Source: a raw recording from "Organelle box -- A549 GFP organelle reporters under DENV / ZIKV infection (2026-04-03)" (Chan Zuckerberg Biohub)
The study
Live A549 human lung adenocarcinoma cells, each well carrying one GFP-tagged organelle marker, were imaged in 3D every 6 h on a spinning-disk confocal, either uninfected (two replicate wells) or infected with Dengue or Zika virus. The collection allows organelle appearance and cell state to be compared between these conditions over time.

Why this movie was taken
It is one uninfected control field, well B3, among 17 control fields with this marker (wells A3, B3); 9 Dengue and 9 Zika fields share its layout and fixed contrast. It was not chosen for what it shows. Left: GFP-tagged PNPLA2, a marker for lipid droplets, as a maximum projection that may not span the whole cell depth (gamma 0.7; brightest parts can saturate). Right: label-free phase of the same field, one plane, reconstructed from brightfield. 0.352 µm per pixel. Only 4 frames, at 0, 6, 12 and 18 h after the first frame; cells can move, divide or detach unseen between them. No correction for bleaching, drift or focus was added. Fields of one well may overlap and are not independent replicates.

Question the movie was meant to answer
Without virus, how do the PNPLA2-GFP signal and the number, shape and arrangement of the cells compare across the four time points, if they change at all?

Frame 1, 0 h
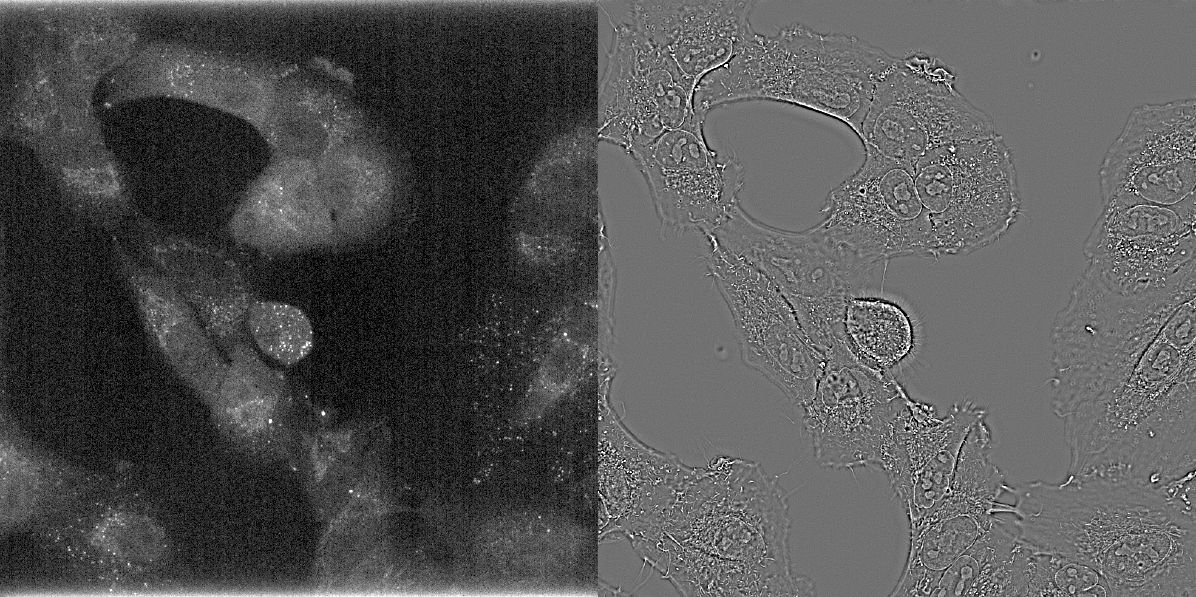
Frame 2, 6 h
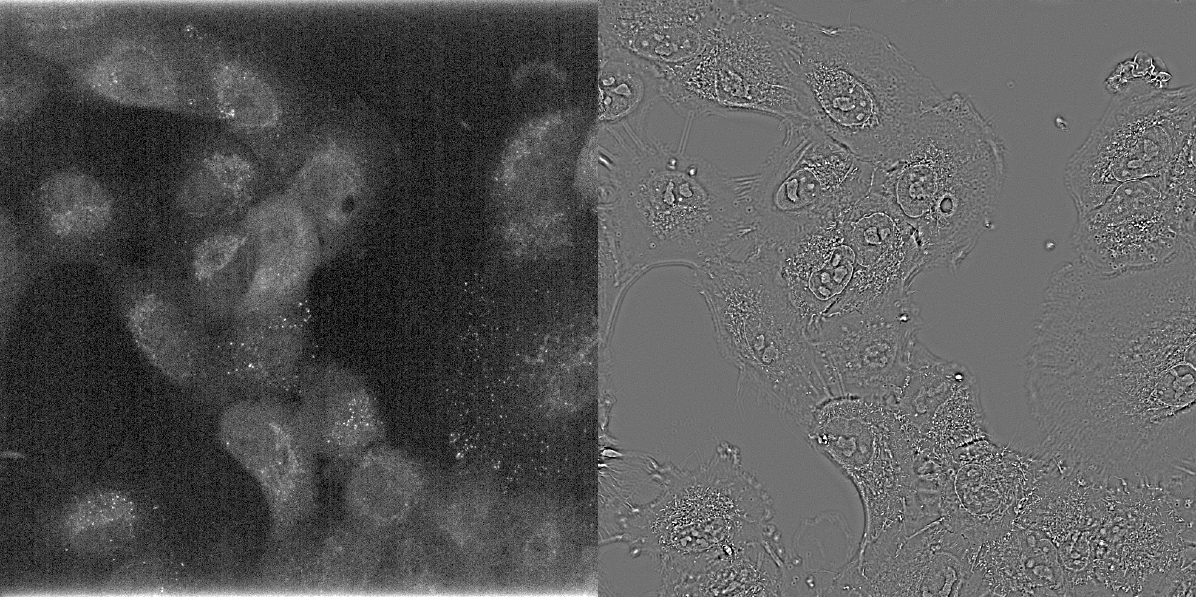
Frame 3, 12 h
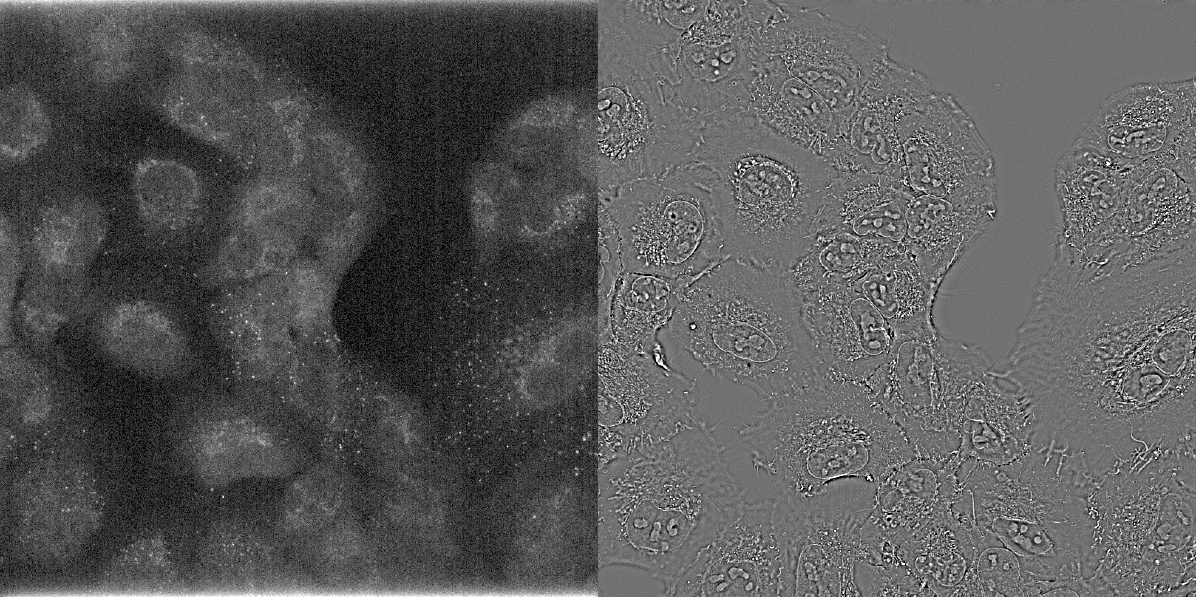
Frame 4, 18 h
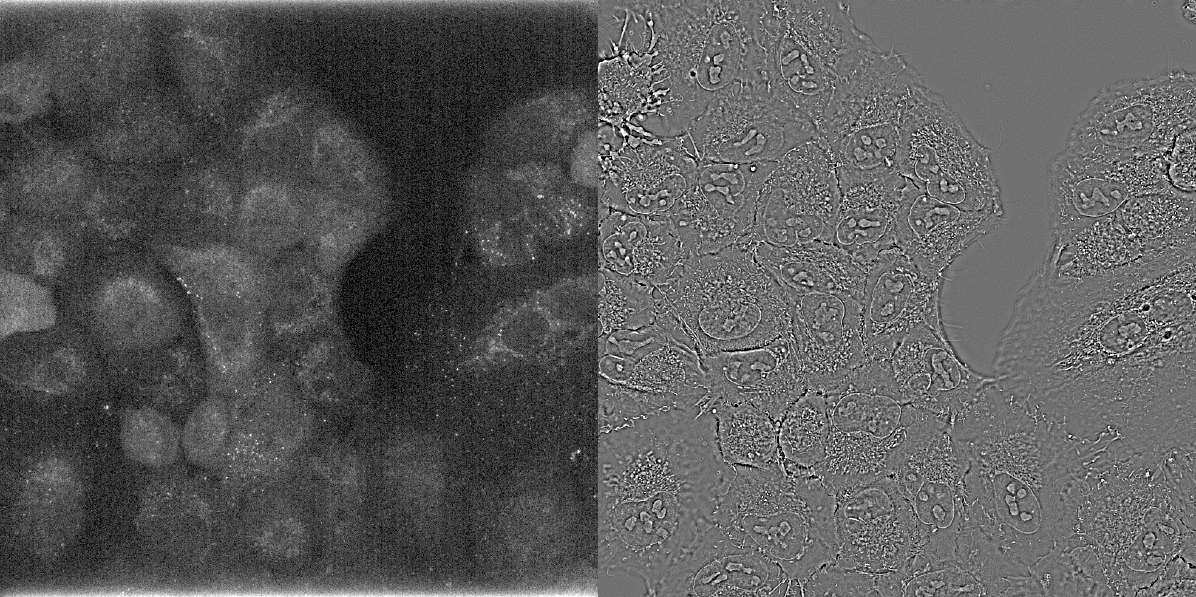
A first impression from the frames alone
Long-lived peripheral field of PNPLA2 puncta thins as perinuclear lipase signal sharpens. Seen: scattered puncta lie far from the nuclei in a very thin region at 0, 6 and 12 h, while neighbours hold theirs mostly near the nucleus. At 18 h these puncta are sparser and the signal rims the nuclei in a narrow, dense cell body. Known: droplets can move on microtubules, and PNPLA2 can shift between droplets and ER. Inference: this cell keeps a dispersed droplet pool for about 12 h, then retrieves it, consumes it or takes lipase off it. Thickening of the cell body could brighten the perinuclear signal without any transfer of protein.

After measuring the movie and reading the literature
Outlying lipase spots persist; nearer ones thin
In one very flat uninfected lung cancer cell, small spots of a fat-digesting enzyme lie far from the nuclei in all four pictures over 18 hours; only spots nearer the cell body become fewer, and the enzyme signal around the nuclei does not rise to match.

A broad, flat cell at the right edge of this uninfected field carries PNPLA2 puncta far out in its thin sheet. This is one cell in one movie. The puncta are not noise: 47, 49, 44 and 23 pass a strict contrast at 0, 6, 12 and 18 h, with no inverted-noise peaks and at most one in the empty gap. A nuclear pair in all four frames fits one binucleate cell, but continuity is inferred.

The tests that would separate movement, consumption and loss of lipase (puncta tracks, lipid dye, ER marker, z-stack) cannot be run here. The test of where puncta are lost went against the first reader. Beyond 30 um from the reference nucleus there is no loss: about 38, 36, 35 and 37 per 1000 um2 at contrast >12 (12 vs 18 h p=0.9). Even bright puncta there fall only weakly (p=0.49). The drop is within 30 um, where bright puncta go 29, 18, 25, 9; for dimmer ones 6 h is nearly as low as 18 h. The whole-sheet halving is strongest at one threshold (p=0.007) and fades at higher ones (p about 0.3). A field-wide automated mask shows no fall in thin-area density. The outermost field is therefore persistent.

The nuclear rim is crisp at 18 h, but mean perinuclear GFP is flat at 48-50 and its contrast is highest at 0 h, when the periphery is also rich. Body puncta do rise from 15 to 28 between 12 and 18 h, the one result in favour of retrieval; 0 h had 27.

The projection could contribute: it may not span the cell, so a local depth change could remove bright peaks. General bleaching or defocus is unlikely, since puncta in the cells above increase (19, 18, 25, 34). Display scaling was undone before measuring.

Of five other movies, one control in the other well has clear flat cells with dispersed puncta. In 2 of 2 such cells density does not fall at 18 h. There puncta match refractile dots at 6-18 h; in the target this test was inconclusive.

I commit to ordinary repositioning and turnover of a sparse droplet pool in a moving, reshaping cell (about 0.6, cause untested); depth sampling is the main rival (about 0.2).

The record reports no result and no paper was found. Nearest known is droplet dispersal to the periphery in starved cells (PMC4446796); a dispersed-to-perinuclear change through S phase is also published (PMC6469922). Only a single-cell example with tagged PNPLA2 remains.

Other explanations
(a) Incomplete z coverage or local focus in the projection: about 0.2. For: the projection may not span the cell, and a local change could remove bright peaks. Against: far puncta in the same sheet are retained, fine phase texture is crisp, neighbours gain puncta. Still open without the stack.
(b) Retrieval of droplets to the cell body: about 0.08. For: from 12 to 18 h body puncta >20 rise 15 to 28 and the near sheet loses 25 to 9. Against: farthest puncta stay; body mean flat; 0 h has 27 body puncta with a full sheet; no tracks.
(c) Consumption of droplets: about 0.05. For: bright-puncta density in thick areas falls from 0 to 18 h in 6 of 6 movies (main 17.5 to 8.8, uninfected1_2 30.1 to 10.0; uninfected2_0 only 10.8 to 8.4). Against: crowding, thickness and shot noise confound that measure; neighbours gain puncta.
(d) Lipase leaves droplets for ER or nuclear envelope: about 0.02. For: ATGL sits on ER when delivery is blocked. Against: no rise in perinuclear mean, rim contrast highest at 0 h.
(e) A different cell at 18 h, or chance variation among few puncta with a favourable threshold: about 0.05. For: p falls below 0.01 at 1 of 8 thresholds for the whole sheet. Against: near-zone loss holds at >10 to >22.

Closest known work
Nearest: PMC4446796 (opened at passages): in Vero cells droplets cluster round the nucleus after loading and disperse on detyrosinated microtubules after unloading, more without glucose; droplets >20 um from the cell centre are counted. Same: a dispersed peripheral droplet pool whose position can change. Differs: dye-stained droplets, starvation, another cell line. What is left as new is only one unperturbed A549 cell seen with tagged PNPLA2 at four times.
PMC6469922 (opened at passages): NIH 3T3 droplets are dispersed in mid S phase and perinuclear in late S and at most other times. Same: dispersed to perinuclear change without stress. Differs: synchronised or fixed populations; no cell-cycle marker here.
PMC3138737 (opened at passages): ATGL needs GBF1/Arf1/COPI to reach droplets and sits on ER when this is blocked. Same: the two pools proposed by the reader. Differs: depletion; no spontaneous switch.
PMC11721518 (opened at passages): DFCP1 prevents dynamic dissociation of ATGL from droplets in starved cells. Same: lipase can leave droplets. Differs: starvation, molecular manipulation.
PMC3669214 (opened, passages returned were only references; abstract): C-terminal parts of GFP-tagged ATGL target droplets. Differs: targeting motifs, no time course.

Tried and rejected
Puncta threshold >8 marked noise; replaced by inverted-peak and gap controls. My first reading, that the whole peripheral field halves at 18 h, rested on threshold >20; the sweep and the split at 30 um reject it for the far field. Shells from a check agree: 20-30 um 32, 22, 32, 8 but 30-40 um 24, 21, 19, 15 per 1000 um2. Whole-frame focus or bleaching: made unlikely by neighbours. Phase co-localisation: positive in uninfected1_2, not decisive in the target. Automated thin/thick areas: thin masks have 0-2 inverted peaks, thick ones up to 104, so thick areas serve only as background.

